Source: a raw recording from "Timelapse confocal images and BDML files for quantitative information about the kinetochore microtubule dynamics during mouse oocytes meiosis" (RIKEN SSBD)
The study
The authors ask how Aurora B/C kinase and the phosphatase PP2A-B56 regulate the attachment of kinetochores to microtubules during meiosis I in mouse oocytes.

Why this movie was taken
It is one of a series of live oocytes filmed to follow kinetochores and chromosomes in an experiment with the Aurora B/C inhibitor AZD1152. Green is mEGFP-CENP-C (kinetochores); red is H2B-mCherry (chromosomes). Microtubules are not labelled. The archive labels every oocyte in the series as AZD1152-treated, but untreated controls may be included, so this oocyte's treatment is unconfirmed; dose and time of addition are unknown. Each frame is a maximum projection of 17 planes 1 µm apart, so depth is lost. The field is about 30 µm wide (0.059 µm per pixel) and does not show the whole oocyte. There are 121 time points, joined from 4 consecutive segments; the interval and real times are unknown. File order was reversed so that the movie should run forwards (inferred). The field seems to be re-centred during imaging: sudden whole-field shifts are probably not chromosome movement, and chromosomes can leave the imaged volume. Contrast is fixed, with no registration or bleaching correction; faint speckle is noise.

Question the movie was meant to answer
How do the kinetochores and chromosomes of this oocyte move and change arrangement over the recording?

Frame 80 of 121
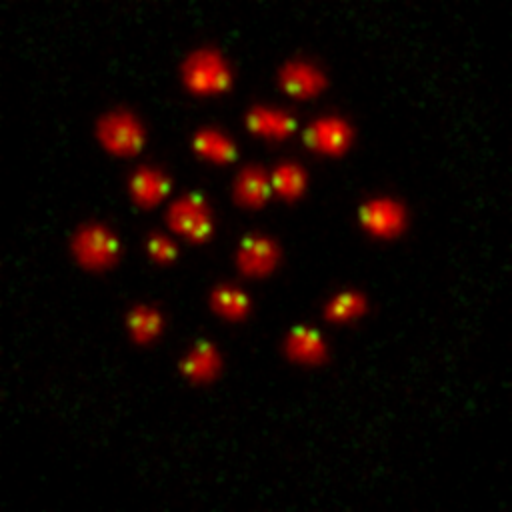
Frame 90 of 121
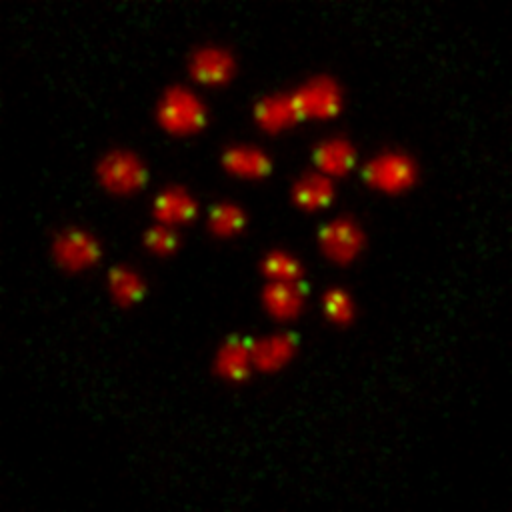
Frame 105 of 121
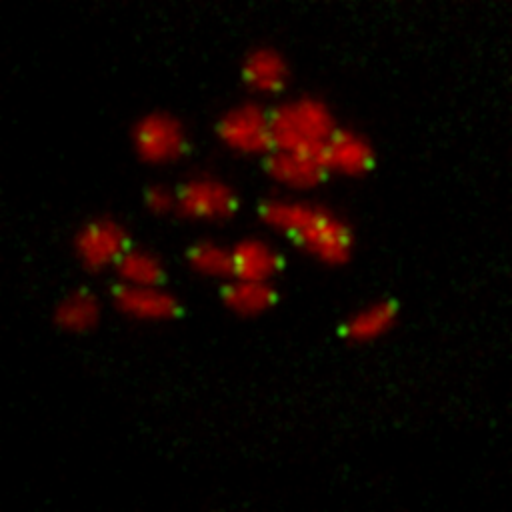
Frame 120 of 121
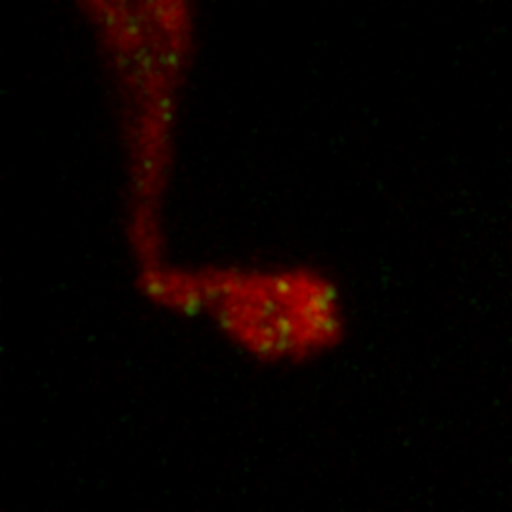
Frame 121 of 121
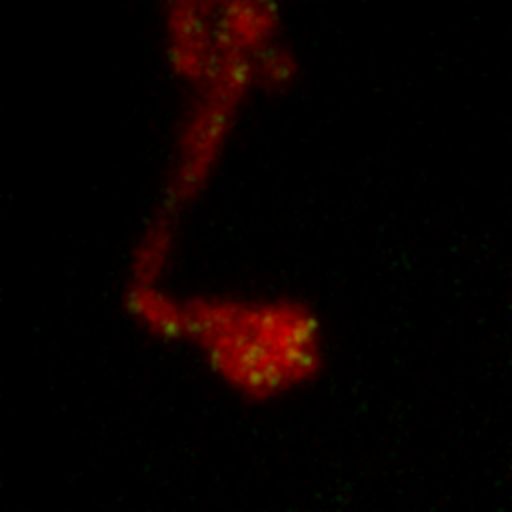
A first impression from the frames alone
Anaphase I divides unsegregated chromatin and leaves a long bridge containing kinetochores. Frames show that at least one bivalent separates at 111-112. By 114 the group is a tangled mass with CENP-C foci spread throughout, and by 117 the mass is pinched into two lobes. By 120-121 a continuous strand about 2 µm thick joins two masses, with foci in both masses and along the strand. From established knowledge, clean anaphase I gives two sets led by kinetochores, and ordinary bridges are mostly trailing arms. I infer that whole chromosomes, or homologues still joined, lie in the strand and that a cleavage furrow or polar-body neck closed on them. Wrong attachments with active separase, incomplete cohesin or crossover resolution, and entanglement would all fit. Aurora B/C inhibition could cause it, but treatment is unconfirmed.

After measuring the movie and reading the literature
Chromosomes clump, then stretch into a bridge
In this one mouse egg cell, and in one of three others from the same series, the chromosomes clumped at the first division instead of moving apart in two clean groups, and were drawn into two lumps joined by a thread that carries some of their attachment points; this resembles a known failed division when Aurora B/C enzymes are blocked, but whether this cell was treated is not known.

At the first meiotic division each bivalent should split and its homologues travel to opposite sides, led by kinetochores. Oocyte 120716_L5 does this: in two frames its chromatin spread jumps from 3.64 to 8.53 um and an empty gap opens.

The decisive tests of cause cannot be run here: drug status, membrane, spindle, cohesin state and the 3D stack are all missing. What follows about cause is inference.

What is seen in this oocyte: one bivalent parts at frame 111, each half led by a kinetochore. A count meant to show that most bivalents part did not rise, although it rose in two other oocytes, so general splitting is unproven. The group contracts instead of opening (spread 4.61 to 3.57 um by frame 114), gains a waist at 116-117 and is drawn into two lobes. At 120-121 a strand about 10 um long still joins them. Its thin part holds 4 CENP-C foci in frame 120 and 3 in frame 121, against 0.03 or fewer expected from background, and none in frame 119; two foci lie side by side in both later frames, and bleed-through is unlikely. Part of the strand has none. The cell is not seen to divide.

Projection matters. Red signal falls 41% before the stretching, so chromatin may have left the stack. A whole missing set is unlikely, as 32-41 foci remain in frames 113-117 against 18-23 for one set in L5, but any one focus could lie above or below the strand.

In total 2 of 4 oocytes form such a strand. In 120713_L12 it collapses into one mass. Oocyte 120716_L12 gathers into a compact mass without a strand and L5 divides cleanly.

The best reading, at about 0.7, is that anaphase began, poleward segregation failed, and a polar-body neck stretched the chromosomes. Aurora B/C inhibition as the cause is about 0.5. The nearest paper opened reports that mouse oocytes without Aurora B and C activity contain univalents and begin, then retract, polar bodies, as with AZD1152 (PMC3937256). Unresolved homologues remain a real rival, since furrows trap chromosomes when securin persists (PMC6168559), as does light damage in an untreated cell.

The record has no paper text and the source paper was not found. Only the direct view of kinetochores within the strand is left as possibly new, and its meaning is untested. I treat this as a clear example of a known kind of failure.

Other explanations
(a) Homologues still joined in many bivalents (cohesin, crossovers or entanglement) while the neck closes. For: only 1 of about 20 bivalents was seen to split and the blob count does not rise; furrows trap chromosomes when securin stays (PMC6168559). Against: the one split, and the blob rise in the sibling. Untested; about 0.2, and it may coexist with the best explanation.
(b) Light damage, overexpression or ordinary variation in an untreated oocyte. For: signal fading, no confirmed control. Against: L5 divides cleanly over 151 filmed frames, though its treatment is also unknown. About 0.2.
(c) Projection or lost depth: sets separated along the optical axis, or foci above or below the strand. For: 41% red loss and weaker foci. Against: 32-41 foci persist in 113-117 against 18-23 for one set, and a single body bends and lengthens over 5 frames. About 0.08 for the whole picture; higher for any single focus.
(d) Ordinary trailing arms. Against: foci in the thin part in 2 of 3 frames tested, no pole-led sets. About 0.05.
(e) Splice or display artefact. Against: smooth shape change in 113-121 and no outlying frame difference. Below 0.02.

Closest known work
Nearest, PMC3937256 (opened): AURKC-DN mouse oocytes, with both Aurora B and C disrupted, contain univalents, begin a polar body, fail cytokinesis and retract it; phenotypes stated to be identical to ZM447439/AZD1152. Same: drug class, homologue parting, failed division. Differs: treatment here unconfirmed; no kinetochore-bearing strand in the passages read. Left as new: only the direct view of CENP-C foci in a stretched strand, in 2 oocytes.
PMC6168559 (opened): chromosomes do not segregate and are trapped in the cleavage furrow after Cdk1 inhibition with securin intact. Same: chromatin in a furrow. Differs: homologues do not part.
PMC8280194 (opened): timing of separase activity before polar body extrusion; no strand in the passages read.
PMC8629431 and PMC5268449 (not opened; seen): Rec8 cleavage, and Kif4 in mouse oocytes.

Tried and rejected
Blob counting to show that most homologues part: rose in L5 and 120713_L12 but not in the main movie, so that claim was dropped. Strand foci at frame 119: none found. Connected components and total foci could not tell joined from parted homologues. Axial dip failed once chromatin bent and is used only for L5's empty gap. Skeleton width was distorted by side branches; row profiles were used. First intensity script failed, replaced.

